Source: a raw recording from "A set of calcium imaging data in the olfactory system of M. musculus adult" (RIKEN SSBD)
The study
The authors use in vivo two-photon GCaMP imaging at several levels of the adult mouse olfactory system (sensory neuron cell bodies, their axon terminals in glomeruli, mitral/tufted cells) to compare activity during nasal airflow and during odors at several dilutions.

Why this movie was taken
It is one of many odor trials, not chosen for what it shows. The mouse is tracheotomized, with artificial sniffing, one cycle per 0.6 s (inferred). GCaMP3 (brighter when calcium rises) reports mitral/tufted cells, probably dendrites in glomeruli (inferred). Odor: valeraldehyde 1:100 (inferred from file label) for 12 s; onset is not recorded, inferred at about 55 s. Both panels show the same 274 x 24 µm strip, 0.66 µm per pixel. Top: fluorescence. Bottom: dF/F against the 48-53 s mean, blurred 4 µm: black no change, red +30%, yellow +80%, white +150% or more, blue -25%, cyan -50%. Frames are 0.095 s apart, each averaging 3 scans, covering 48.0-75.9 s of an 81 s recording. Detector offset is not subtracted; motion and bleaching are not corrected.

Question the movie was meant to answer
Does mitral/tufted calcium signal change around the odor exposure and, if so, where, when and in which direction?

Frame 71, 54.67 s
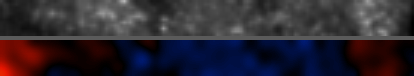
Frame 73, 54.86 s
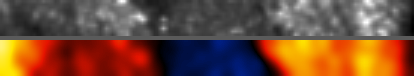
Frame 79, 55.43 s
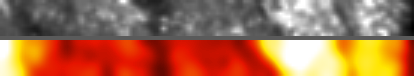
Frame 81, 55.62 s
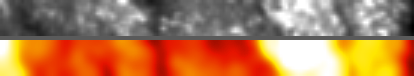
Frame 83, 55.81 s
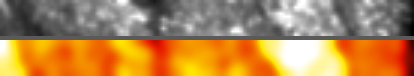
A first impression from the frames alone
The same tufts respond at odor onset, fall silent during odor, and respond again after the inferred offset. The kymograph shows an abrupt rise near 54.7 s, decay to near baseline by about 62 s, a quiet stretch, then renewed activity from about 67.3 s, within a second of the neighbor's collapse. Earlier notes found the brightness pattern matches the odor peak, and that three other trials repeat the post-odor split. Known: off-responses occur in some mitral/tufted glomeruli. Inference: excitation may be held down by lateral or presynaptic inhibition during odor and released afterwards. Lingering odor fits less well because the strongest odor responder is silent by then.

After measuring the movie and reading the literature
Edge glomerulus fires, fades during odor, then returns
In 4 of 4 trials from one mouse, one probable odor-relay unit at the edge of the image lit up when a strong odor came on, faded to about a tenth of its peak while the odor continued, and lit up again for seconds around and after the inferred end of the odor, this time pulsing with the artificial sniffs.

What is untested comes first. No odor trace, blank, dilution series, varied duration or sensory-axon recording exists in the movies offered. Offset timing is inferred and the cause cannot be decided here. Everything below is one edge structure in one field.

Mitral/tufted dendrites in a glomerulus report what sensory neurons send and what bulb inhibition takes away. The first reader saw a dim left-edge region respond at odor onset, go quiet and respond again. This holds in 4 of 4 trials. In the main movie dF/F is +1.14 at onset, about +0.10 at 62-66 s and +0.69 after 70 s. About a tenth of the peak remains, so it is reduced rather than silent. Onset and return occupy the same pixels (pattern correlation 0.91-0.95) and in-plane motion is about 1 um in both the quiet and active epochs. Blur, 95 ms averaging and the excerpt cannot produce the sequence, which also appears in the gray panel. Z-motion was not tested.

The two phases differ in form. The return pulses with each 0.605 s sniff at 0.15-0.18, against 0.006 before odor, in phase with neighbour B. At equal mean brightness the pulsing is 1.5-6.6 times stronger than during the fade, in 12 of 12 non-independent comparisons, with the weakest contrast in the last file.

Inference, about 55%: a sensitive receptor channel is overloaded by strong odor, transmits poorly, and recovers as odor thins, with residual odor driving each pulse. Recovery takes 1.3-2.6 s after the strongest responder half-falls, and across files the fade comes later and the recovery sooner as that responder weakens. A falling dose would do this, but dose and trial order are assumed and n is 4.

Several measurements go against it. The structure starts before B, C and D in 4 of 4 trials but ties with E, and E never returns. Its onset peak has no dose trend and may be flattened by indicator saturation. It never drops below baseline during odor.

The first reader's release from inhibition stays possible, about 27%. It fits less well because recovery is slow, three other regions stay suppressed, and the depth of the fade does not follow D or E.

The kind of event is in print. PMC11633753 shows fade and rebound of the most sensitive mouse glomerulus at high dose, with the fade already in sensory terminals. PMC8474650 counts on-and-off glomeruli at 28 of 500 and did not see complex forms in input, which favours the bulb. What is left as new is the sniff-locked form of the return. The likely source paper could not be opened and may plot it. I score it as a repeatable new case of a known kind.

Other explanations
1. Release from lateral or presynaptic inhibition (about 27%; the first reader's idea). For: A begins to rise within about 0.3-0.9 s of D's half-fall. Against: half-recovery takes 1.3-2.6 s; C, D and E stay below baseline; A's residual is 0.10-0.13 although E ranges from -0.01 to 0.49 and D from 0.81 to 0.57 across trials. n = 4, and slow or region-specific inhibition is not excluded.
2. Mitral/tufted depolarization block or rebound within the bulb (about 10%). A brief rebound fits poorly with 8 s of pulsing; recovery from block does not.
3. Changed airflow drive at valve switching (about 6%). For: A pulses in phase with B, which is airflow-locked before odor. Against: A's rhythm before odor was 0.006.
4. Motion, focus, bleed-through or display processing (about 2%). In-plane shift is similar when A is quiet and active. B pulsed before odor while A did not, which rules out leak from B. Z-motion untested, but it would have to affect one edge, sniff by sniff, in 4 of 4 trials. Blur (4 um), 3-scan averaging (95 ms against a 605 ms cycle) and the 48-75.9 s excerpt could not create the fade and return, which also appear in the gray panel; the excerpt does hide how the second phase ends.

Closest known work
Nearest: PMC11633753 (opened): mouse, ethyl tiglate and hexyl acetate. Same: the most sensitive ('primary') glomerulus fades quickly at high dose and rebounds later, with rebound delay increasing with dose; seen in mitral/tufted cells, and the fade also in sensory terminals, unaffected by GABA-B plus D2 antagonists; modelled as depolarization block with rebound. Different: GCaMP6f; there the strong dose makes the primary glomerulus lag others and drop below baseline, whereas A is among the first and stays above baseline. Left as new: the second phase pulses with each sniff at an amplitude absent before odor and weaker at matched brightness during the fade; not described in the passages read.
PMC8474650 (opened): mitral/tufted glomeruli with both on and off responses in 28 of 500 measurements; complex forms 'not seen in the input measurements', which supports a bulbar origin and counts against my reading.
PMC3578271 (opened): offset responses in juxtaglomerular neurons that follow odor duration; a different cell class.
PMC11908152 (opened): high-affinity inputs saturate and become open to inhibition at high dose; concentration curves.
PMC5890244 (opened): earlier responses to high-affinity ligands; offsets not addressed in the passages read.

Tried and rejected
- My first claim that A is first in the strip in 4 of 4 trials was narrowed: with three thresholds and two panels, A and E tie. Probability of the sensitive-channel reading lowered from 65 to 55%.
- Smooth onset as proof of tonic firing: dropped, since indicator saturation could flatten the peak; replaced by the matched-mean test.
- Exponential fit of the second rise (3.6, 2.4, 1.9, 1.0 s) replaced by model-free half-recovery, because fitted start and time constant trade off and the main movie is still rising at its end.
- Registration failed once on an unsupported argument, rerun.
- In-plane drift and leak from B rejected.
- 10% onset threshold dropped: baseline sniff pulses in B and E cross it.
- Scaling of A's suppression with D or E across trials: none seen, n = 4.
- Source paper: not found.

